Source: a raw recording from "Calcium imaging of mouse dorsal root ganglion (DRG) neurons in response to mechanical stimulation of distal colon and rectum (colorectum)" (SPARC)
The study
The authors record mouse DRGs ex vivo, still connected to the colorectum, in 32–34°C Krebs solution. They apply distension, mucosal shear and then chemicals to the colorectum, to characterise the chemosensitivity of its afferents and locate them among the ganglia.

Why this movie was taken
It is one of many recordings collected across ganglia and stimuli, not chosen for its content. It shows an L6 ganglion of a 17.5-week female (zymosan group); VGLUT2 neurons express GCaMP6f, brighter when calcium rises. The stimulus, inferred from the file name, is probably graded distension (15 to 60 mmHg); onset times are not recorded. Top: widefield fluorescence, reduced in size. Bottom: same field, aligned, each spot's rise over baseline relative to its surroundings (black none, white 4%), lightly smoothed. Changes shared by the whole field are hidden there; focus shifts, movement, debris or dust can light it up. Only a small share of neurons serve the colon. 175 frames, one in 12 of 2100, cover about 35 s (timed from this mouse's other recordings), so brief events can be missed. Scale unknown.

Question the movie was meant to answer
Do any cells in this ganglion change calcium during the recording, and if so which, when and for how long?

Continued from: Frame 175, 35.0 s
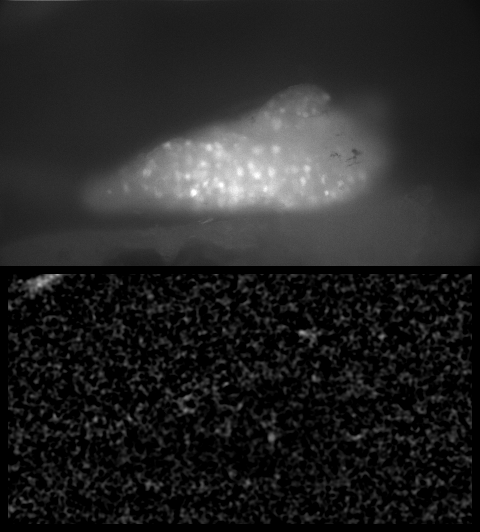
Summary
Sensory neurons in this L6 ganglion send one axon branch to the periphery and one to the spinal cord. If the colorectum is stretched, its mechanosensitive endings should fire; spikes reaching the soma admit calcium, and GCaMP6f brightens the cell briefly. Here most somata stayed at baseline for 35 s. The ganglion itself was displaced four times, at about 5.6–10.5, 12.3–16.9, 18.7–23.5 and 25.1–30.0 s, with the third and fourth jumps the largest, and rested in between. These probably mark the four distension steps, which in this preparation were 15, 30, 45 and 60 mmHg for 5 s each (PMC6513768). A small spot at the upper margin gave repeated fast-rising, slowly fading transients of about 4–7%, before, during and after the displacements. A broad spot at the far end was nearly flat in the first displacement, then reached about 1.5, 3.3 and 4% in the second, third and fourth, fading over 1–2 s after each. Mid-body somata brightened many times, but in step with a spot outside the tissue, so these are probably moving material.

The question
The movie answers this partly. The upper-margin spot is the best evidence of a cell changing calcium: clear transients peaked at about 0.6, 8.2, 10.9, 14.7, 16.1, 22.1 and 33.0 s, the briefest lasting about 1 s and the longest 2–3 s. At 21.5–23.5 s it rose within 0.2–0.6 s and decayed while the tissue barely moved and its neighbour stayed flat. Smaller rises at 5.6, 12.5–12.9, 18.9 and 25.5 s came with the jumps, so a response to stretch cannot be separated from movement there. The far-end signal is the best candidate for a distension response: it took about 1 s to build at 18.7–19.7 s and outlasted the return at 30.2 s, when an edge signal caused by displacement dropped at once. It stays a candidate because no soma is visible. The mid-body signals and the rings are not responses; the rings lie in the same places over another animal's ganglion. Stimulus times are inferred from the movement, and brief or weak responses could be missed.

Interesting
First, the ganglion's movement may record the stimulus. Three distension recordings of this ganglion share the same four-step timing, while a shear recording shows one displacement lasting about 22 s. Distension pulling on the attached nerve would explain this. I am fairly sure of the timing, less of the pressures. Recording pressure together with the images would test it.

Second, the far-end signal may be a deep colorectal afferent. In the shear recording at the same focal plane it also rose, by about 3%, and faded slowly afterwards. Yet in the second distension recording, probably at another depth, it was bright at the start, faded by about 10 s and did not respond. It also rises too slowly for the earlier study's criterion of 3% within 200 ms. Moved debris or focus change is the alternative; confidence is moderate to low. Imaging at several depths with a calcium-insensitive label, then blocking spikes at the nerve, would help.

Third, the upper-margin spot fired without a clear link to stretch, and similar transients of about 4–5% occurred at the same place in the shear recording. Spontaneous calcium transients occur in mouse DRG neurons in inflammatory pain (PMC11017743), so zymosan could promote them; one cell cannot show that. Confidence that it is neuronal is fairly good, low for the cause. Unstimulated recordings from zymosan and saline mice, with lidocaine on the nerve and retrograde tracing from the colorectum, would test this.

